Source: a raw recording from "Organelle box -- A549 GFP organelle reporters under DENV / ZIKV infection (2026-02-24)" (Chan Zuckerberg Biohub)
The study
Live human lung adenocarcinoma A549 cells, each well carrying one GFP-tagged organelle marker, are imaged in 3D every 6 h on a spinning-disk confocal under dengue virus, Zika virus or no infection (two uninfected replicate wells). The aim is a collection of organelle and label-free images across conditions.

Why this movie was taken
It is one of 8 dengue fields with the MAP4 marker; 9 Zika and 18 uninfected fields share its layout and contrast. It was not chosen for what it shows and may be uneventful. Left: GFP-MAP4, marking microtubules, as the archive's maximum projection, which may not span the whole cell depth; gamma 0.7, and the brightest parts can saturate. Right: label-free phase of the same field, one plane. Scale 0.352 µm per pixel. There are only 4 frames, at 0, 6, 12 and 18 h after the first; filming began a few hours after virus was added, exact delay and dose not given. No channel reports which cells are infected. Cells can move, divide or detach unseen between frames. Bleaching, drift and focus are uncorrected. Fields of one well may overlap and are not independent replicates.

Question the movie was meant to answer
In a well given dengue virus, what happens, if anything, to the microtubule marker, cell shape and cell number over 18 h, and does it differ from uninfected wells?

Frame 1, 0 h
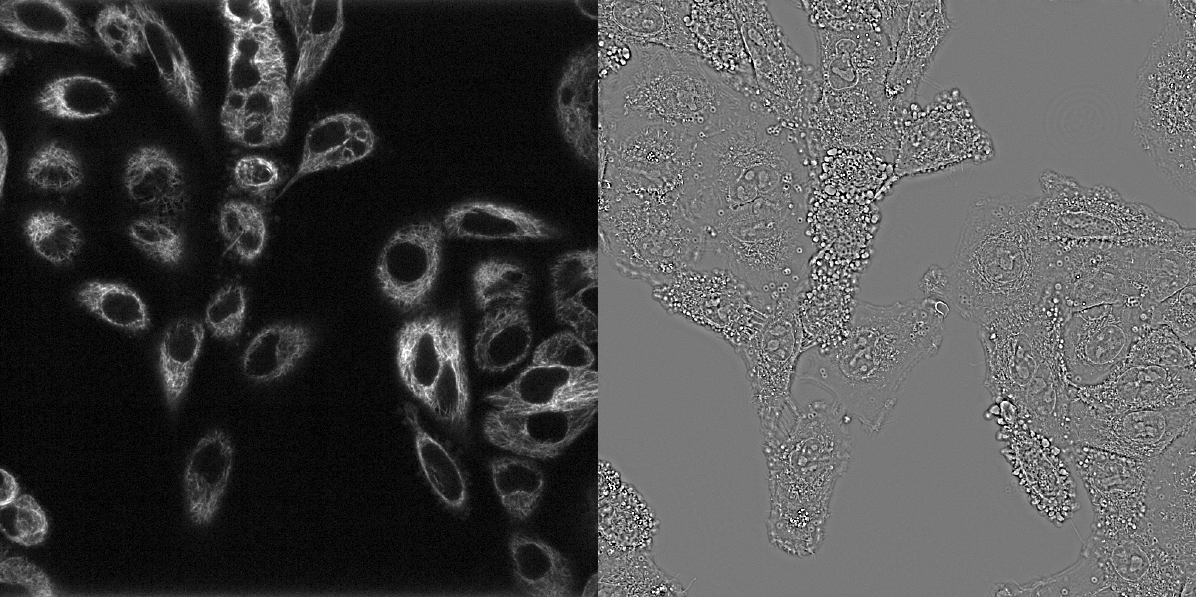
These are A549 lung epithelial cells, growing as spread islands with open substrate between them. GFP-MAP4 binds along the microtubule lattice, so it reports the tracks on which kinesin and dynein move organelles and which help shape the cell. In other work, dengue enters by endocytosis, uses microtubule-based transport and replicates on remodelled ER near the nucleus. The experiment asks whether this array, cell shape or cell number then changes.

A few hours after virus was added, most cells keep an interphase array: fine, curving filaments surround a nucleus that excludes MAP4, and I see no clear mitotic spindle. Phase shows broad, thin lamellae reaching well beyond the MAP4 signal, probably because the projection misses the flattest, lowest cytoplasm, so this need not mean microtubules are absent there.

The cells already differ. In the central column, and in an elongated cell on the right, some are compact and covered in small rounded knobs. These bulge past the cell edge, outside the microtubule cage, so most are probably surface blebs rather than internal granules. One small column cell has its MAP4 packed into a bright ring. A neighbouring teardrop-shaped cell and the large one above the column have several cavities, with microtubules bent around them, probably vacuoles or, in the larger cell, extra nuclei or lobes. Stress, crowding or early infection could explain these features, but an uninfected field also holds a blebbed cell with a bright MAP4 ring at its first frame, so they are not a mark of dengue.

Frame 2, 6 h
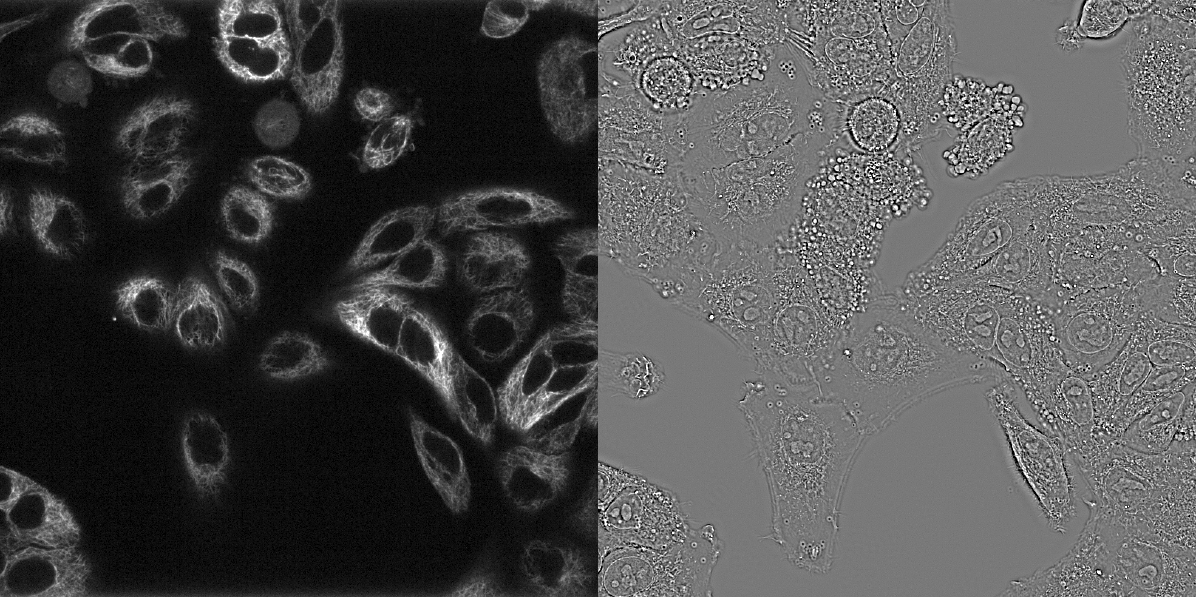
The two islands are still spreading and have now joined: the cell below the central column and the right-hand island meet through broad lamellae, while most cells keep a filamentous MAP4 array around the nucleus.

Two cells have rounded up, with refractile outlines and faint, even MAP4 instead of a mesh. They have probably entered mitosis, dismantling the interphase array, with any spindle lying mostly outside the projected planes; the one above the column shows a faint central streak. The one near the upper left carries a few small blebs at its edge. Dividing cells can bleb too, so early death is possible there but not shown. On the right, two cells lie where one spread cell with a round nucleus stood, suggesting an unseen division or a neighbour moving in.

In the teardrop cell's place, at the island's edge, are two compact bodies covered in blebs, with thick MAP4 bundles: probably stressed or dying, perhaps after division. Yet the elongated cell on the right has withdrawn its blebs and is now smooth-edged with its filaments intact, so blebbing here need not mean irreversible damage. The cells of the central column are still blebbed. None of this identifies dengue's effect.

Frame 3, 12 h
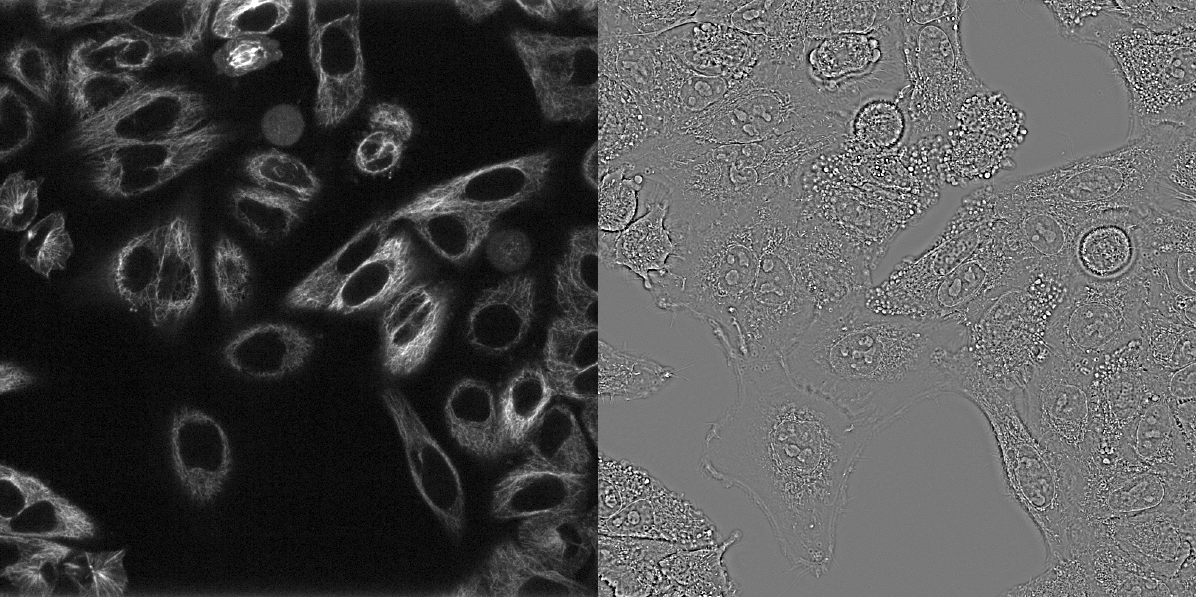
The cells are still dividing and closing gaps, with no collapse of the microtubule array across the field. The islands crowd together as broad lamellae narrow the wedge between them, and the elongated right-hand cell has flattened against the island's edge. Most cells keep a filamentous MAP4 cage around the nucleus.

Two neighbouring pairs, one at the left edge and one at the lower left, have MAP4 fibres fanning out from bright foci, with ruffled or spiky outlines. They are probably new daughter cells, rebuilding their arrays from the centrosome as they respread, although the divisions themselves fell between frames. A compact cell at the upper centre holds a bright knot of MAP4 inside fainter cytoplasm, with blebs and retraction fibres; it could be dividing or contracting under stress.

One rounded cell from 6 h has gone, with spread cells around its place, as expected if it finished mitosis. The other spot still holds a smooth round cell with diffuse MAP4, equally bright but without the faint streak. Mitosis usually takes about an hour, so if this is the same cell, it is probably arrested or dying, which weakens my simple mitotic reading; a second cell rounding there is possible. A new one has rounded in the right island.

The blebbed pair persists with organised MAP4 bundles, so it has not disintegrated. None of this can be assigned to dengue.

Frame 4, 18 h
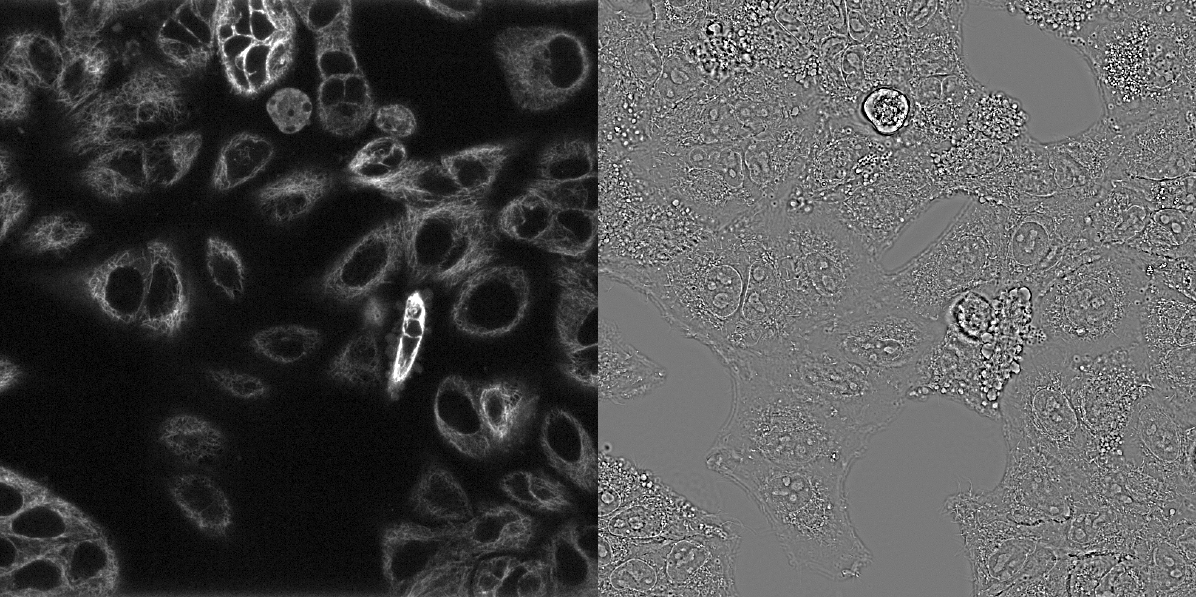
Most cells are still dividing, spreading and keeping a filamentous MAP4 array, while a few fail individually. The lower lamellar cell and the one above it have each been replaced by two cells, probably by division. Spread cells fill the spot where the right-island cell had rounded, as expected after mitosis.

The long-rounded cell has not respread: its diffuse MAP4, now about 1.7 times brighter, has dark holes, and its outline is lumpy, supporting arrest or death with shrinkage and vacuolation. Where a cell with two slit-like cavities lay at the near edge of the right-hand island, a narrow, heavily blebbed body now holds intense MAP4 around chambers, next to a round refractile body with almost no MAP4. The cell has probably contracted, crowding its microtubules into thick bundles, which need not mean more MAP4. In other work, apoptotic cells can rebuild such a microtubule network under the membrane [PMC5713361]. An uninfected field holds a very similar narrow, bright, blebbed body in all four frames, so this form is not specific to dengue. The large chambered cell at the top, where two cells lay at 12 h, may be multinucleate or vacuolated.

The left-edge pair has flattened into ordinary meshes, as new daughters would, and the central column has lost its blebs. I see no general microtubule collapse or cell loss over 18 h, and the uninfected fields likewise keep their arrays as they fill in.

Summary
These A549 cells move organelles along microtubules, which MAP4 binds and stabilises. They take the array apart to divide and rebuild it on respreading. At 0 h most cells held a filamentous cage around the nucleus, while several were compact and covered in surface blebs. By 6 h the islands had joined through broad lamellae, two cells had rounded with diffuse MAP4, and a blebbed pair stood where a teardrop-shaped cell had been. By 12 h spread cells surrounded one former rounding site, another cell had rounded in the right island, and two pairs had fibres fanning from bright foci, probably new daughters. By 18 h spread cells filled that second rounding site, and pairs replaced the two lower cells, as expected from division. The growing sheet had narrowed the gaps and reached the blebbed pair. A few cells failed: a rounded cell, probably the same one since 6 h, became vacuolated, and a narrow blebbed body held intense MAP4. Most cells kept their arrays.

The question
Partly. In this dengue-exposed field, MAP4 stays filamentous in most cells, the islands spread and fuse, and cells cover about 67% of the field at 0 h and 86% at 18 h. By eye I count roughly 38 cells at first and 56 at the end, although cells entering the field contribute and chambered cells are hard to count. Nothing here clearly differs from uninfected cells: three uninfected fields from two wells rise from 75 to 84%, 70 to 95% and 58 to 91% cover, two other dengue fields from 74 to 93% and 76 to 97%, and all keep filamentous arrays and divide. Rounded, blebbed and chambered cells, and a narrow body with intense MAP4, also occur without virus. With one dengue well, few fields and a fixed contrast, a modest difference could be missed. Which cells are infected is unknown: healthy-looking cells could be uninfected, or infected without visible change. The short window also leaves later damage open.

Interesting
1. A cell appears to stay round from 6 to 18 h, then brightens and gains MAP4-free holes. This could be mitotic arrest followed by death, or death from the start. In the uninfected fields I saw no smooth rounded cell persist at one spot across frames, but that sample is small. Prolonged rounding is likely; its cause and the cell's identity are uncertain. Imaging every 10 minutes with DNA, cyclin B1 and caspase reporters would separate these.

2. Chambered cells recur at the top of the field: several cavities at 0 h, two main ones at 6 h, and many at 18 h separated by thick MAP4 partitions, where two cells lay at 12 h. Failed division with fragmented nuclei, vacuoles, or crowded cells could explain this. Multiple compartments are clear; their contents and lineage are not. Uninfected fields contain chambered cells too, so infection need not be the cause. DNA, lamin and endolysosome stains, with viral NS3, would test this.

3. Heavy blebbing at 0 h is not always lasting: the elongated right-hand cell was smooth by 6 h and the central column by 18 h. I am fairly sure of the loss. Recovery from handling or respreading after division are guesses. Dengue can consume lipid droplets in other work [PMC3185800], but knobs that bulge past the cell edge fit blebs better than droplets. Membrane and lipid dyes in mock-treated and infected wells would help.

